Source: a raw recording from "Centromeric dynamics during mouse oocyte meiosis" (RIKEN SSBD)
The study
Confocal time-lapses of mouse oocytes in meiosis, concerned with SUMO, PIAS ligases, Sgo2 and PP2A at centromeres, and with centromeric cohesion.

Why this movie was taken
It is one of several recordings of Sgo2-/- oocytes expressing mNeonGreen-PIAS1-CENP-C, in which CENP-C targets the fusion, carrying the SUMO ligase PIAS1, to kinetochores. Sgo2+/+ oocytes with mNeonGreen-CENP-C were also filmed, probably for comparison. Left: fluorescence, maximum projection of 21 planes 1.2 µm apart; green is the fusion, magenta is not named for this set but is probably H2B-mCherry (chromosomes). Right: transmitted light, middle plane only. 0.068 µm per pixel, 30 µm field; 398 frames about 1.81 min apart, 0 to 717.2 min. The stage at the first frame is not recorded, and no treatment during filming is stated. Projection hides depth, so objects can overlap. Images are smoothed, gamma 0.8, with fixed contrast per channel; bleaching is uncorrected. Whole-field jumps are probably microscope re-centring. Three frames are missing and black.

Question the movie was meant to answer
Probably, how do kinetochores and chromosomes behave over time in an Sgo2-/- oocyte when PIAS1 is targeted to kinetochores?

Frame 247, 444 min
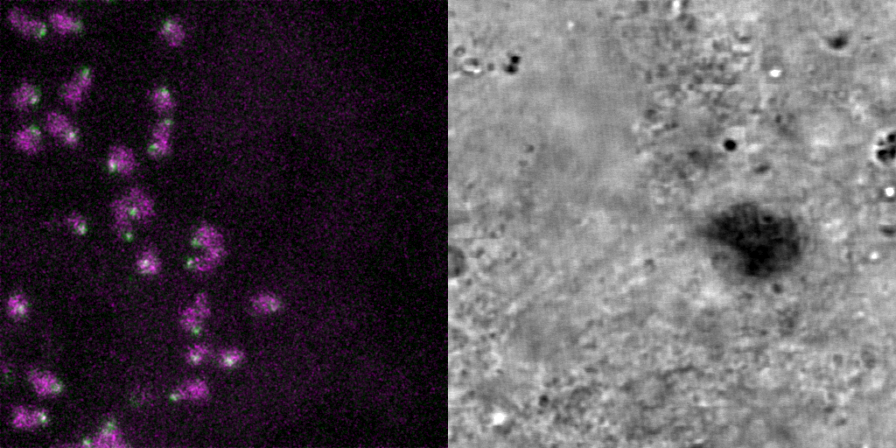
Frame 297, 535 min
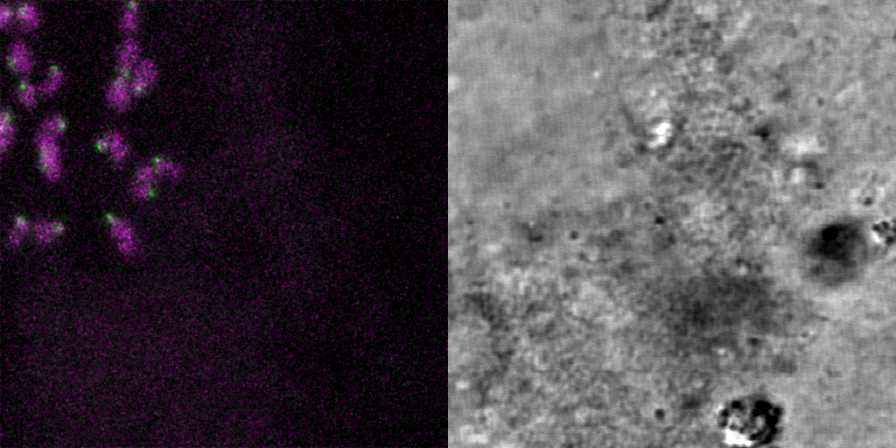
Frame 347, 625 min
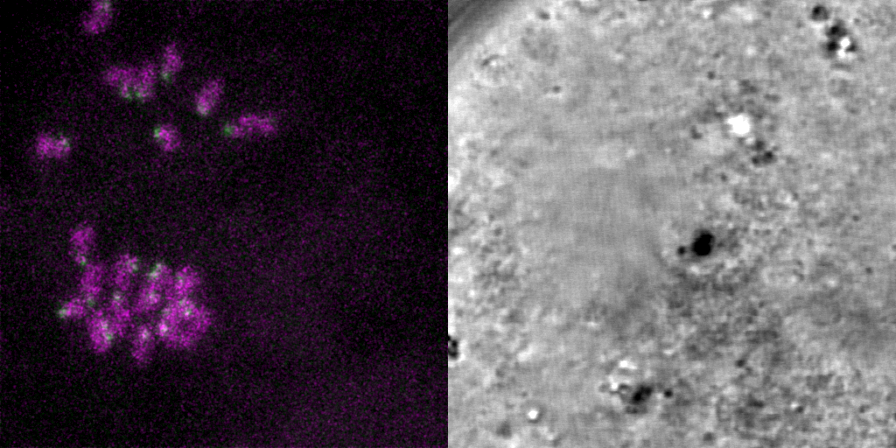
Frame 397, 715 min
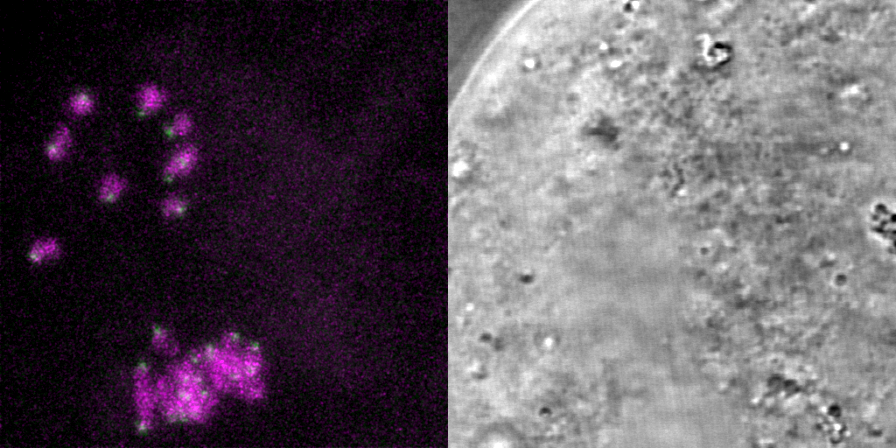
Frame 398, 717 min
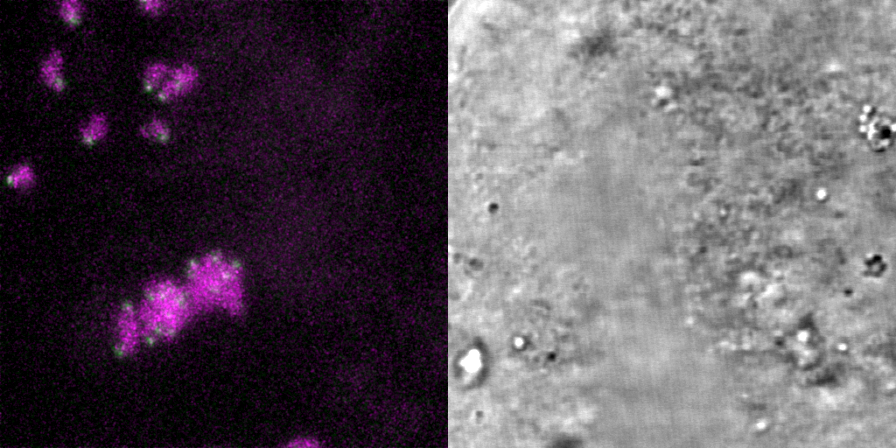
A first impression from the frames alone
A plate forms about five hours after chromosomes scatter. Frames: bodies are scattered by 307 min and no plate is seen through 535 min. A ring-like group is present at 573 min, a loose group at 625 min, and a compact band at 634, 676, 696, 715 and 717 min, with kinetochores at its edges. Established: a single chromatid lacks a sister and should not bi-orient stably. Inference: the spindle may slowly select sister pairs, merotelic chromatids, or arms pushed by chromokinesins. The long delay suggests slow maturation of attachment or spindle bipolarity rather than simple survival of intact pairs, which might be expected to align sooner. The outlying set may be those attached to one pole only.

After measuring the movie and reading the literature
Late partial chromosome plate after sister chromatids scatter
In one mouse egg cell lacking the cohesion protector Sgo2 (and less clearly in two of three similar cells), chromosomes scattered after the first division and hours later part of them was seen gathered in a band while other small bodies stayed apart; whether the band is made of unpaired chromatids, and when it really formed, could not be tested.

First, what could not be tested. There is no spindle label, no z-stack, no Sgo2+/+ meiosis II and no Sgo2-/- cell without PIAS1. So pairing within the band, attachment, the cause of any delay and the role of PIAS1 are all open.

What is seen is this. In this oocyte homologues separate at about 200 min, chromatin stays compact until roughly 285 min, and the bodies then scatter. From about 630 min a band about 10 by 5 µm is the largest object in 19 of 19 listed frames, with small bodies outside it. The first reader's central observation is real. A late band or group recurs in two of three sister recordings: clearly in L6, briefly in L4, not in L1, which is often out of view.

Three measurements went against the first reader. The onset is only an upper bound: around 540-550 min most chromatin is outside the field, and a cluster then enters from the left. Chromatin fill does rise in view from 44% at 553 min to 76% at 628 min, though rotation of the group in projection could contribute. Dense groups had already formed and dispersed at about 338-388 min. And kinetochores do not line the edges: their profile across the band matches the chromatin.

Composition is undecided. Small outlying bodies show one focus in 275 of 280 observations, repeated measures of the same bodies; in L6 this is 201 to 297 of 312 depending on threshold. The L7 band holds about 17 single-body equivalents of signal, a rough lower bound from a projection. That fits 17 chromatids or 8-9 dyads. Loss of all sister cohesion is reported in sgol2-null oocytes (PMC3816256), favouring unpaired chromatids; human cells losing cohesion keep pairs at the equator (PMC3149067), favouring residual dyads. I put these at 0.5 and 0.35.

The inference that a long delay implies slow attachment maturation does not follow, because neither the true onset nor a normal timing is available here. Projection can merge bodies, hide pairing and exaggerate compactness, but is unlikely to create an elongated band for 85 min.

The nearest paper opened is PMC3816256; what may be left as new is the late partial band in live cells. Congression without bi-orientation is accepted in mitosis (abstract), so I treat this as a new case of a known kind. The probable source, Ding et al. 2018, could not be opened. Kinetochore counts in the original stacks plus a spindle label would decide.

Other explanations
1. Residual dyads, kept by leftover cohesion or PIAS1 targeting, form the band while single chromatids are outliers (0.35). For: in human cells with uncoordinated cohesion loss, sisters at the equator stay paired and single chromatids lie off the plate (PMC3149067); 17 equivalents could be 8-9 dyads. Against: reported absence of cohesion in Sgol2 nulls. Test needed: z-stacks or spreads; not possible here.
2. Not exclusive of the others: substantially earlier assembly, out of the field or face-on (0.4). For: most chromatin is out of frame at 540-550 min and the group enters already clustered. Against: fill rises in view from 44% to 76% between 553 and 628 min, though rotation could contribute.
3. Non-specific clumping or degenerating chromatin (0.15). For: no spindle marker; L6 is near round at frames 385-390. Against: elongated for about 85 min in L7, discrete foci.
4. Pure projection or display artefact (<0.05). Against: 19 of 19 listed frames, across many re-centrings. Fixed contrast cannot create the shape, but projection can merge bodies and exaggerate compactness.

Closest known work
NEAREST OPENED: PMC3816256 (keyword passages): sgol2-null mouse oocytes, single chromatids in metaphase II spreads, second division called completely defective from total absence of sister cohesion. Same: genotype and unpaired chromatids. Left as possibly new: a late, partial band in live meiosis II-like cells with PIAS1 at kinetochores (L7 and L6, briefly L4).
PMC3149067 (opened at keyword passages): human mitotic cells after long arrest; single chromatids off the plate, paired sisters at the equator. Same: plate plus scattered single chromatids. Differs: a plate disperses rather than forms; somatic; supports rival 1.
PMC12436617 (opened at keyword passages): single chromatids after uncontrolled separase; states that without sister connection tension-bearing bipolar attachment fails. Differs: no late plate in the passages read.
PMC8629431 (opened at keyword passages): SGOL2, REC8 cleavage and chromatid formation in live oocytes; no late plate in the passages read.
PMC8013787 (opened at keyword passages): dyads to chromatids after activation; no late plate in the passages read.
PMC5372006 (abstract only): congression does not require bi-orientation or kinetochore force balance in mammalian cells.
PMC6680117 (abstract only): over 20% merotelic or lateral attachments in mouse metaphase II.

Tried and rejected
Low-threshold foci counting (several foci per body, noise) was replaced by a stricter detector run at three thresholds; L7 is stable across them, L6 is not. 'Kinetochores at the edges' was tested by distance profile and not supported in L7 or L6. True absence of a band before 535 min was rejected as a claim because chromatin was out of frame and transient dense groups occurred. A pure projection accident was rejected from persistence. Use of the Sgo2+/+ movies as negative controls was rejected because neither reaches meiosis II. The L1 and mid-L6 fill values were not used because a polar-body-like mass dominates the field.

